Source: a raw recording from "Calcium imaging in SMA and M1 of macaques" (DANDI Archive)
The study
The authors expressed the calcium indicator GCaMP6f by AAV, preferentially in projection neurons, in deep layers of the supplementary motor area (SMA) or primary motor cortex (M1) of four rhesus macaques, and imaged them through an implanted gradient-index lens with a head-mounted one-photon miniscope, at rest or during arm reaching.

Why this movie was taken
It is one of many recordings collected to compare neuronal activity between rest and reaching, and to test for synchrony and sequences. Here awake male macaque U, 4 years old, is at rest with no task; the area is M1. No stimulus is given. Left: raw fluorescence, mostly out-of-focus glow. Right: same field, local dF/F above each pixel's 25th percentile in the clip, diffuse background removed, from 0 (black) to +2.4% (white). GCaMP6f brightens as calcium rises with firing; fine speckle is noise, and tissue movement can also outline vessels or steady spots. The clip runs 0 to 29.8 s in 150 frames, two raw frames averaged per frame (raw rate 10 Hz), pixels binned 4x4, axes swapped; no motion or bleaching correction. Scale not recorded. The excerpt was placed around one randomly chosen event from the authors' table, so it may be uneventful.

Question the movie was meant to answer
Which, if any, M1 neurons change their calcium signal at rest, when and where, and do any change together?

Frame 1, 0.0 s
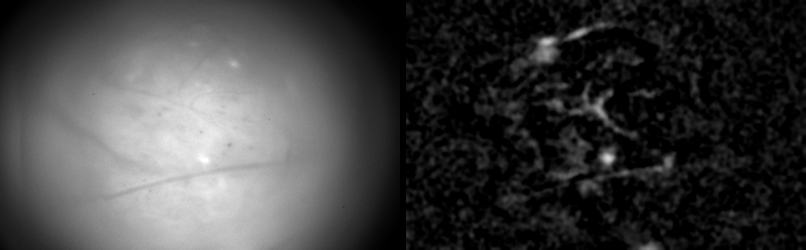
Deep-layer M1 projection neurons, some of which may send axons toward the brainstem and spinal cord, carry GCaMP6f here. When such a neuron fires, calcium enters through voltage-gated channels, binds the sensor and brightens the cell. In other preparations the signal rises within a few hundred milliseconds of a spike burst and decays over about a second or more, so single spikes may go unseen. The monkey is resting, so the experiment asks which neurons fire without a reach to drive them, and whether any do so together.

The tissue sits under a diffuse glow from labelled cells and neuropil above and below focus, crossed by blood vessels that appear dark because haemoglobin absorbs light. One compact, soma-sized spot just above the large vessel is bright in the raw view and also raised in dF/F, so this is probably a neuron with elevated calcium. A patch near the top and another at the lower edge are raised too. The elongated signal along the large vessel more likely reflects slight tissue displacement or a blood-flow change than firing. The branched figure in the centre resembles dendrites, but faint vessels cross there, so its identity is open. One frame cannot separate activity from movement; a transient's decay would.

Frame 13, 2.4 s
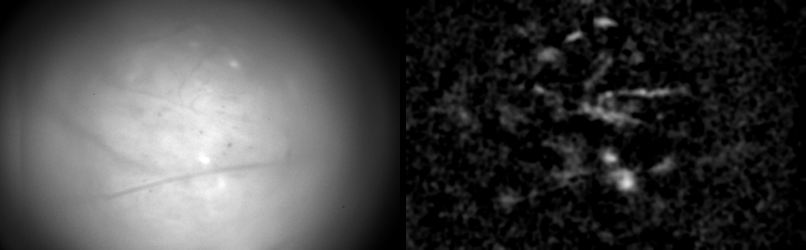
A second M1 neuron has probably fired a burst at rest, as part of wider activity. A soma-sized spot just below the large vessel leaves the noise at 1.8–2.0 s and peaks at 2.4 s, also brightening in the raw view, as expected when calcium enters during spikes.

The diffuse glow rises with it and peaks in the same frame, by about 1.8% in tissue away from the central loop and 3.5% around it. Out-of-focus neurons and neuropil are the likeliest source, because background swings in microendoscope data come largely from neurons outside the focal plane (PMC7842953). The uneven size argues against a lamp change, and the rise is faster than vessels usually dilate; a slight focus shift remains possible.

The first neuron does not join in. It brightened by 0.4 s and then faded gradually, so the two somata were not synchronous. The patch beside the arching vessel near the top also rose, to a maximum near 0.8 s, and then faded in place, so it may be another active cell, out of focus. The branched central figure changed from fork to hook to streaks along faint vessels, which favours blood flow or displaced vessel edges over dendrites.

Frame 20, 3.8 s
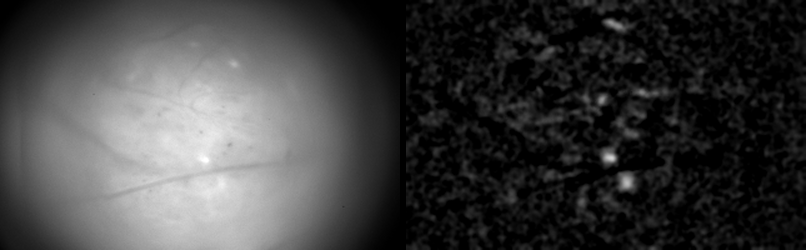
The second neuron, below the large vessel, is slowly clearing its calcium. It was brightest at 2.4 s and has lost only about a third of its rise 1.4 s later. That is slow for GCaMP6f after one brief burst, so some further spikes probably followed. The wider glow behaves differently, returning almost to its lowest level by 3.8 s. The broad activity was therefore brief, while this soma stayed raised.

The neuron above the vessel holds a roughly steady raised level, so it is probably still firing at a low rate, with new spikes replacing the calcium being removed. Both cells are elevated together, but their onsets differed, so this overlap is not evidence of synchrony.

Vessel-shaped streaks along the large vessel and the oblique one beside it appear and vanish within about 0.2 s, too quickly for typical GCaMP6f decay. Pulse or breathing probably shifts the vessel edges. These streaks have largely subsided by 3.8 s while both somata persist, further separating firing from movement. A small central spot now visible lies on the loop and is too brief to call a neuron.

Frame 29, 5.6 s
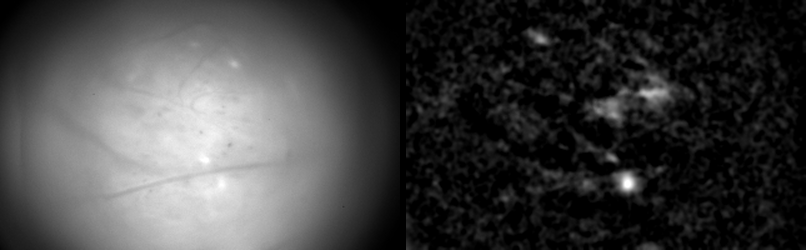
The neuron below the large vessel has fired again before clearing its earlier calcium, and activity around it rises too. Its decay stops around 4.0–4.4 s; its signal then steps up at 4.8 s and again by 5.6 s, its brightest so far. Two steps suggest successive bursts, each adding calcium faster than pumps remove it.

The diffuse glow climbs over the same interval, from its lowest level at 4.0–4.2 s to about 5% higher around the loop and 2% higher away from it by 5.6 s. Because this repeats the joint rise at 2.4 s, the neuron probably takes part in activity shared by many out-of-focus neurons and neuropil.

The neuron above the vessel does the opposite, losing much of its signal by 5.6 s, so it has probably slowed its firing. The tissue also slips sideways by a fraction of a cell width between 5.0 and 5.8 s, which may exaggerate this fade but cannot explain the neighbour's large rise.

Around the looped central vessel, signal appears as an arc at 4.4 s, then a ring, a streak and two patches. The arc and streak follow the vessel and fit blood flow, but the patches filling the area appear as the local glow rises, so out-of-focus activity probably contributes.

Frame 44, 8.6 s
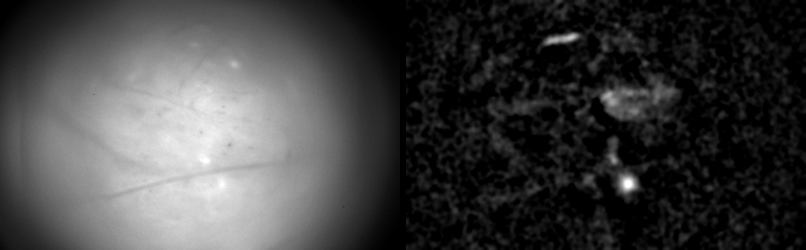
M1 activity peaks broadly here, and the neuron below the large vessel peaks with it. The diffuse glow reaches its maximum at 6.4 s, about 8% above its 4.2 s low around the loop and 4% above it elsewhere. That soma is strongest at 6.4–6.8 s, dips at 8.0 s and steps up again at 8.2 s, when the glow also makes a smaller second rise. Shared timing suggests the cell belongs to a wider active group, although its centre is near the display ceiling, which may hide smaller bursts.

A third, smaller spot joins in between the loop and the neuron above the vessel. It appears at 6.2 s, peaks at 6.4 s, falls by about half within 0.6 s and then persists faintly in place, so it is probably another neuron. A fainter patch near the far limb of the arching vessel is also raised from about 5.6 to 8.2 s. The neuron above the vessel does not take part.

The central signal has spread into a broad patch within the loop, where the glow rose most. Out-of-focus neurons or neuropil are therefore its likeliest source, more than pulse-like movement.

In the thin arching vessel, bright segments advance over the crest, probably gaps in the red-cell column letting more fluorescence through.

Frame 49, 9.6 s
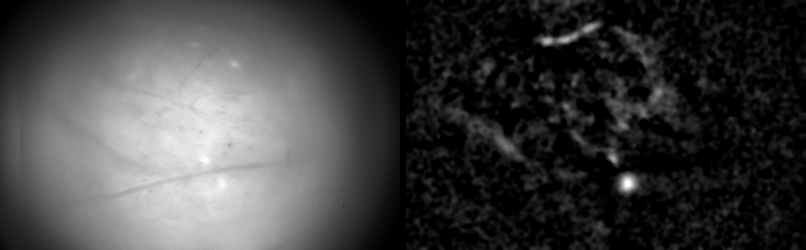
The neuron below the large vessel is probably still firing. Its soma stays compact and strongly raised through 9.6 s, so new spikes must be replacing much of the calcium being pumped out, though it begins to dim after 9.2 s. The neuron above the vessel remains only faintly raised and shows no clear transient. The small spot between it and the loop stays weakly raised without a new onset.

The wider activity is subsiding. The diffuse glow falls across the field between 8.6 and 9.2 s, most strongly around the loop, and recovers slightly by 9.6 s. The central patch fades with it: it holds to 8.8 s, then thins and breaks up, leaving faint fragments by 9.4–9.6 s. This shared fall fits calcium clearing from out-of-focus neurons and neuropil, although blood volume could contribute. The neighbouring soma dims less, so it probably keeps firing after the group quietens.

Blood continues to flow through the arching vessel: successive bright segments enter the near limb and move toward and over the crest, so the stretch looks repeatedly lit rather than stalled. A weak streak along the oblique vessel is probably movement.

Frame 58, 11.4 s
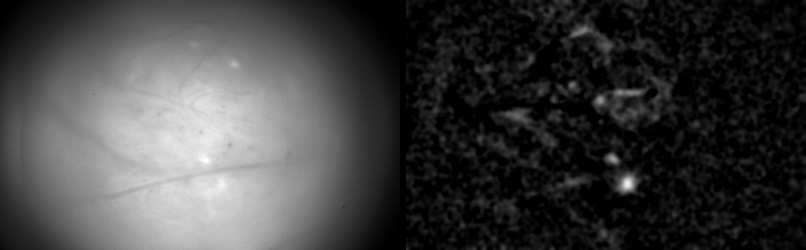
The neuron below the large vessel is probably still firing, but more slowly. Its soma has stayed fixed and compact through 11.4 s, yet its calcium has declined steadily to about two-thirds of its 6.6 s peak. GCaMP6f would normally have decayed well within those five seconds, so continuing spikes remain the likeliest support for the signal. The neuron above the vessel becomes a slightly rounder, clearer spot at 11.4 s, but this is too small and recent to call a new burst.

The small spot between that neuron and the loop loses its persistent signal after about 10.6 s. The diffuse glow also continues to fall, so wider activity is waning alongside the neuron below the vessel.

In the loop, a narrow hook and then a bar move around the bend onto the outgoing branch from 10.8 s, which favours blood flow over neuropil; the faint patch beside them may be what remains of the central signal. The arching vessel's segments also keep advancing over the crest. A new faint patch appears at 11.2–11.4 s on the side of the field beyond the loop's feeding vessel; its source is not yet clear.

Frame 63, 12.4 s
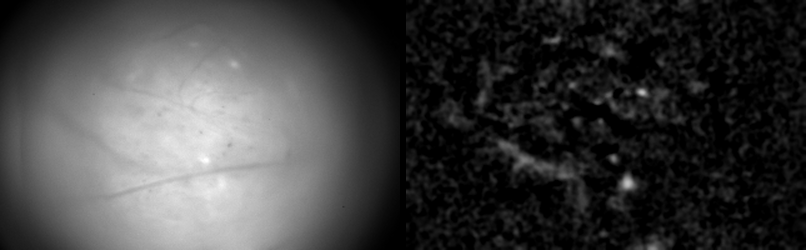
The neuron below the large vessel is firing progressively less. Its soma is still raised at 12.4 s, but its calcium has been falling gradually since about 9 s and is now near half of its 6.6 s peak, as expected when pumps remove calcium faster than spikes replace it. The neuron above the vessel brightens weakly from 11.4 to 12.0 s and then shrinks back to a faint dot, without a clear transient.

A broad streak develops along the oblique vessel between 12.2 and 12.4 s, so tissue movement may affect single frames. It is unlikely to explain the lower soma's dimming, which began seconds earlier and proceeds smoothly.

A patch away from the loop, near its feeding vessel, holds its place from 11.2 to 12.2 s and is nearly gone at 12.4 s. It may be out-of-focus activity or a vessel change; its sudden end is too quick for typical GCaMP6f decay. In the loop, bright segments move outward and leave a small spot on the outgoing branch, again probably flowing blood.

A diffuse patch at the lower edge rises from 12.0 s. It is cut off by the field border, so out-of-focus activity and movement cannot be separated there.

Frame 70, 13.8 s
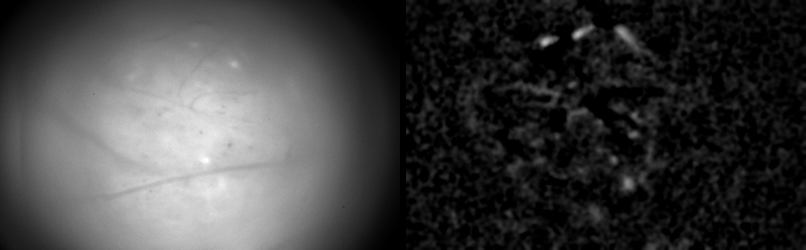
The neuron below the large vessel continues to fire less, so calcium removal outpaces entry. Its soma dims gradually over these 1.4 s, from about half to under a third of its highest level, but is still raised at 13.8 s. The fall continues whether the oblique vessel is bright or quiet, so reduced firing is likelier than movement or a focus change. The neuron above the vessel stays a faint dot with no transient, so nothing here suggests joint firing.

The streak along the oblique vessel collapses to a patch at 12.6 s, is almost gone at 12.8 s, returns at 13.4 s and vanishes by 13.8 s. That is too irregular for a soma and fits vessel displacement or changing blood flow.

In the arching vessel, separate bright segments now alternate with dark gaps, and in the raw view the loop and its outgoing branch become darker. Red-cell-rich and plasma-rich stretches passing through fine vessels would explain both. The lower-edge patch fades slowly rather than flickering, and is still faintly raised at 13.8 s; such a slow fall fits calcium better than pulse movement, but its source remains undecided because the border cuts it off.

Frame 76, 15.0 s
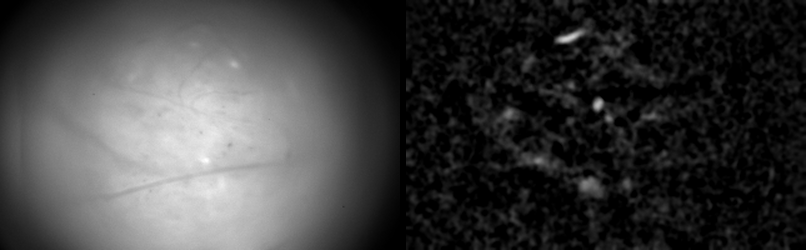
A further M1 neuron has probably fired a brief burst beside the loop, on the side facing the large vessel. A spot rises there at 14.2 s, peaks at 14.4 s and fades in place by 14.8–15.0 s, the rise and fall expected of a short GCaMP6f transient. It is somewhat broad, and a thin vessel passes nearby, so it may be out of focus or partly vascular.

The neuron below the large vessel has largely stopped its sustained firing: its calcium has fallen to about a fifth of its peak by 15.0 s and its soma is only a faint spot. The neuron above the vessel loses even its faint remnant. The brief burst therefore occurs without either of them.

The bright spot on the loop itself is more likely blood flow than a neuron. A faint blob shifts along the vessel from 14.6 to 14.8 s and becomes compact at 15.0 s, while the loop, dark in the raw view at 13.8–14.4 s, becomes less distinct. Red-cell-rich blood giving way to plasma or a white cell could explain both.

In the arching vessel, separate segments give way to one longer bar, again fitting flow. A patch beside the large vessel changes shape and position, so movement or flow is likelier there.

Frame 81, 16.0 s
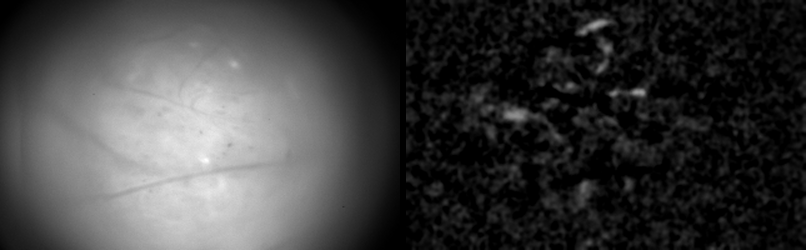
Blood is probably carrying the bright spot at the loop, so the preference for flow over a neuron there is now much stronger. The spot travels around the bend and out along the adjoining branch between 15.0 and 16.0 s, advancing in the same direction at every step and moving faster once past the bend. A smaller spot follows the same curved path behind it. Somata cannot move like this, and pulse or breathing would shift the tissue back and forth. White cells or short plasma gaps between red cells, which let more fluorescence through, fit best.

The arching vessel shows the same process: one segment moves over the arch as another enters behind it at 15.4 s and follows. A diffuse patch beside its near limb does not travel; it rises at 15.2 s and weakens by 16.0 s, so a small calcium event in an out-of-focus cell is possible.

The neuron below the large vessel only clears its last calcium and the one above shows no transient, so neither fires a clear burst. A patch away from the loop, near its feeding vessel, brightens from 15.0 to 16.0 s while keeping its place. That fits local activity better than drifting blood, but its edges vary and its source is uncertain.

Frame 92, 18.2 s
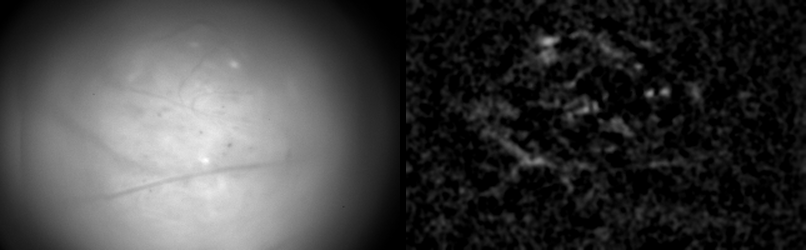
Neither M1 neuron beside the large vessel fires a detectable burst in these 2.2 s. The cell below it clears its last calcium slowly, reaching baseline by about 17.6 s, and the one above shows no transient, so nothing suggests joint firing.

Blood flow supplies the clearest change. Two small spots travel outward along the branch beside the loop from 17.2 to 18.2 s, following the course of the earlier one. They are probably white cells or plasma gaps. Over the same period the loop and its ascending branch darken in the raw view, as red-cell-rich blood refilling them would do.

The patch away from the loop stays in place, peaks near 16.2 s and fades over about a second from 16.6 s, which fits calcium clearance; a line along the thin vessel leading to the loop then appears, so a vascular source remains possible. By 17.8–18.2 s streaks outline this vessel, the oblique one and, faintly, the large one. Changes along several vessels at once suggest a slight tissue shift.

Beside the arching vessel's near limb, a diffuse patch begins to rise at 18.0 s and is clear at 18.2 s, with a bright blood segment next to it. It is where the patch lay earlier, so renewed activity in the same out-of-focus cell is possible; its decay is needed to tell.

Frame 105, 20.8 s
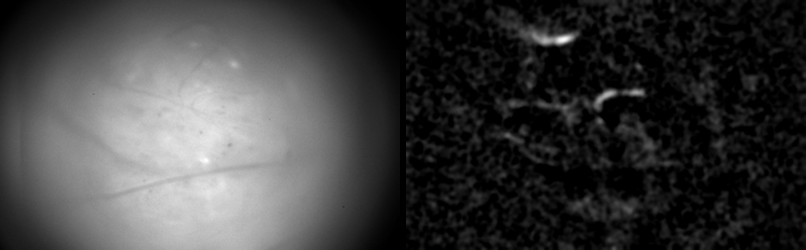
A neuron or patch of neuropil out of focus beside the arching vessel's near limb has probably fired. Its diffuse patch peaks at 18.4–18.6 s and then fades in place over about two seconds, reaching a faint remnant by 20.4 s, as calcium clearing from GCaMP6f would. Blood segments move past and over the crest meanwhile without setting its level, so the vessel alone is an unlikely source.

The two neurons beside the large vessel stay quiet. The area just below it shows only faint, shifting patches, and the cell above no transient, so there is no joint firing to judge. The patch away from the loop, near its feeding vessel, returns in the same place from 18.4 to 19.8 s; its source is still uncertain.

At the loop, a long bright segment outlines the bend by 19.6 s, becomes a compact crescent at 20.0–20.4 s, then extends onto the outgoing branch by 20.8 s, following the earlier spots. The loop's dark outline fades in the raw view meanwhile, so a longer plasma-rich stretch is probably replacing red cells. The arching vessel likewise carries segments to its far limb, and a new one enters the near limb at 20.4 s.

The oblique vessel's broad streak at 20.0 s largely clears by 20.4 s, probably a slight tissue shift.

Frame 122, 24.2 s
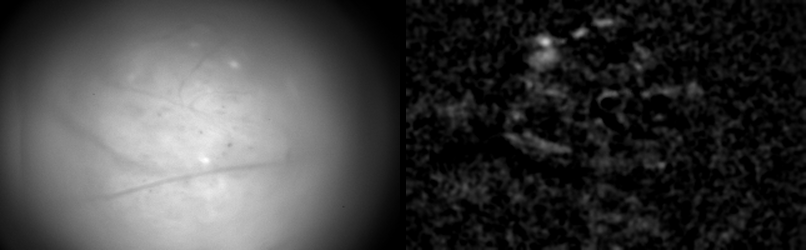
The neuron, or neuropil out of focus, beside the near limb of the arching vessel has probably become active again. A rounded, diffuse patch absent at 23.6 s begins at 24.0 s and is clear at 24.2 s, in the same place as the patch that peaked at 18.4–18.6 s. It lies off the vessel, unlike the compact spot next to it, which is probably blood. Long bright segments filled the vessel from 20.8 to 22.4 s while this patch stayed weak, so passing blood alone does not produce it.

Blood flow explains most other changes. In the arching vessel, a long segment crosses the crest by 22.0 s and others follow it. At the loop, one segment leaves along the outgoing branch by 21.4 s, and another enters at 22.4 s, rounds the bend and reaches the branch by 23.6 s. Repeated passage in one direction supports plasma gaps.

The neuron above the large vessel brightens slightly from 23.4 to 24.0 s, but faintly outlined vessels accompany it, so a small tissue shift is as likely as a few spikes. The area below has only faint, shifting patches, so no joint firing appears. Paired lines along the oblique vessel suggest displaced vessel edges.

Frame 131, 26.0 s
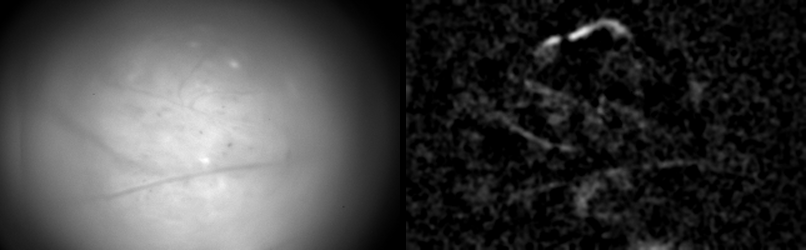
The M1 neuron, or out-of-focus neuropil, beside the near limb of the arching vessel has probably fired and is now clearing its calcium. Its rounded patch is brightest at 24.4–24.6 s, stays strong at 24.8 s, then fades in place to less than half by 25.6 s. In the raw view a wider halo brightens around it, as expected from a cell or cells above or below focus. The fixed position, repeated appearance and fall over a second or more fit a GCaMP6f transient better than flow, although some local blood-volume change cannot be excluded.

Blood keeps moving independently of this fade. A bright segment lengthens along the arching vessel from 24.8 s and extends over the crest by 26.0 s, with another following, again probably plasma-rich stretches between red cells.

The neuron above the large vessel shows no transient. Below that vessel, signal shifts from a patch at 25.4 s to a hook at 26.0 s; a weak rise at the earlier soma from 25.8 s is too mixed with these changes to call firing. Lines along the large vessel appear at 25.2 s, vanish and return at 26.0 s, suggesting slight movement. The lower-edge patch rises from 24.8 s and persists but remains ambiguous, so no joint firing is established.

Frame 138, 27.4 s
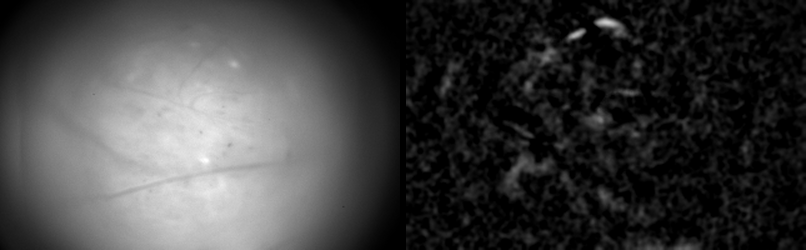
An M1 neuron has probably fired a brief burst beside the loop, on the side facing the large vessel. A compact, soma-sized spot is absent at 26.2 s and strong at 26.4 s, then fades in place through 26.8–27.2 s and is nearly lost in noise by 27.4 s. This fast rise and roughly one-second fall fit calcium entry and clearance reported by GCaMP6f. The spot lies where a broader one flashed at 14.4 s, so the same cell has probably fired twice. It appears after the lines along the large vessel have subsided, which argues against movement, and it stays put, unlike the blood-borne spots.

Blood keeps flowing past it. Two segments advance over the arching vessel from 27.0 to 27.4 s, and a thin streak moves outward from the loop over the same frames, again probably plasma gaps.

The neuron above the large vessel shows no clear transient. The one below has at most a weak elevation, present from before 26.4 s and lost in shifting patches by 27.2 s, so the burst beside the loop seems to occur without a clear partner. A faint patch near the loop persists from 26.8 s, but is too weak and irregular to count as one.

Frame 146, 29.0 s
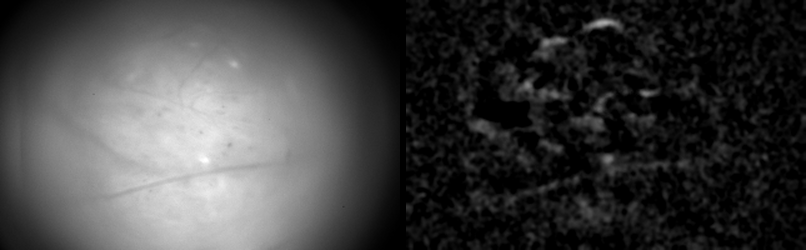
The M1 neuron or out-of-focus neuropil beside the arching vessel's near limb has probably fired again. Its rounded patch, faint at 27.2 s, is strong by 27.6 s and fades in place to a weak remnant by 28.8–29.0 s. Another fast rise and fall over a second or more, about three seconds after the last large one, strengthens the case for calcium, although blood passing alongside could contribute.

The cell beside the loop, on its large-vessel side, probably fires again as well. A spot returns at 28.0 s exactly where the burst of 26.4 s appeared, weaker than before, and loses its compact shape by 28.4 s. It comes about 0.4 s after the patch by the arching vessel, so the overlap does not establish synchrony.

Blood still moves independently: a segment enters the arching vessel's near limb at 28.2 s and reaches the crest by 29.0 s, while another rounds the loop onto its outgoing branch.

The neuron above the large vessel reappears as a small spot at 29.0 s, but that vessel is outlined simultaneously, so a tissue shift is at least as likely as renewed firing.

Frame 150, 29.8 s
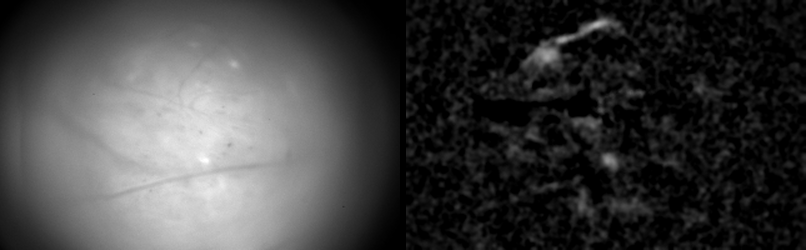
The neuron above the large vessel has probably resumed firing. Its soma-sized spot strengthens by 29.2–29.4 s and stays raised in place through 29.8 s, while the signal along the large vessel largely fades. This corrects the last note, which gave a tissue shift at least equal weight. The rise is modest, and its decay falls beyond the clip.

The neuron or out-of-focus neuropil beside the arching vessel's near limb may be firing once more: its patch is faint at 29.4 s, rising at 29.6 s and broad and strong at 29.8 s, about two seconds after the last rise. A blood segment lies beside it, and its decay is not recorded. It comes well after the other cell's rise, so the two onsets are not synchronous. Meanwhile a plasma-rich segment probably advances up the arching vessel to its crest, and the loop looks darker in the raw view, as red cells refilling it would cause.

The diffuse glow changes little here, so these late, single-cell events occur without the broad rise that accompanied the neuron below the vessel early in the clip.

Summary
Deep-layer M1 projection neurons carry GCaMP6f, which brightens as firing admits calcium and dims as pumps and buffers remove it. At rest, two somata beside the large vessel gave the clearest signals. The one above it was raised at 0.0 s, faded over several seconds, and probably fired again from about 29 s. The one below rose by 2.4 s, partly decayed, climbed in steps to a peak near 6.6 s, then declined gradually from about 9 s to a fifth of its peak by 15.0 s. The diffuse glow rose with it, peaking at 2.4 and 6.4 s and most strongly around the loop, so many out-of-focus neurons and neuropil were probably active too. A smaller spot between the loop and the upper soma joined at 6.2–6.4 s. Another cell beside the loop probably fired at 14.4, 26.4 and 28.0 s.

Blood moved through the same field. Bright segments travelled one way around the loop and over the arching vessel throughout, probably plasma gaps or white cells between light-absorbing red cells. Streaks along larger vessels mostly fit slight tissue movement.

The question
The movie answers this partly. The neuron below the large vessel clearly changed its calcium (2.4–15.0 s). The neuron above it was active at 0.0 s and probably at 29.8 s, though its last decay was not recorded. Two smaller cells are probable: one at 6.4 s, and one seen repeatedly beside the loop. The patch beside the arching vessel (0.8, 18.4, 24.4, 27.6, 29.8 s) is probably an out-of-focus cell. Some did change together: the lower soma rose with the wider glow at 2.4 s and again at 4.8–6.4 s, when the smaller spot and the patch within the loop also rose. The upper soma did not join, and later events came singly, so I saw no consistent synchrony between individual cells. A lamp change would not favour the loop so strongly, but a focus shift or blood volume may add to the glow. Thirty seconds and few cells cannot settle how common such joint activity is.

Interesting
First, the early glow rises may be shared population activity at rest, about 8% around the loop and 4% elsewhere at 6.4 s. In another rest clip from this monkey the glow varied by only about 2%, evenly across the field; in a reaching clip it varied more, but still evenly. The monkey may have made a small movement; confidence is low. Video, muscle recordings and a calcium-independent excitation wavelength would test this.

Second, the patch beside the arching vessel recurs in one place and fades over one to several seconds. Its level does not follow the blood segments passing next to it, which favours calcium over a feeding vessel. Two-photon imaging would settle this.

Third, the neuron below the large vessel kept its calcium above half its peak for about seven seconds without a task, outlasting the peak of the wider glow. This probably reflects continued firing, though an unusually slow sensor response in this cell is possible. Simultaneous electrophysiology could tell.

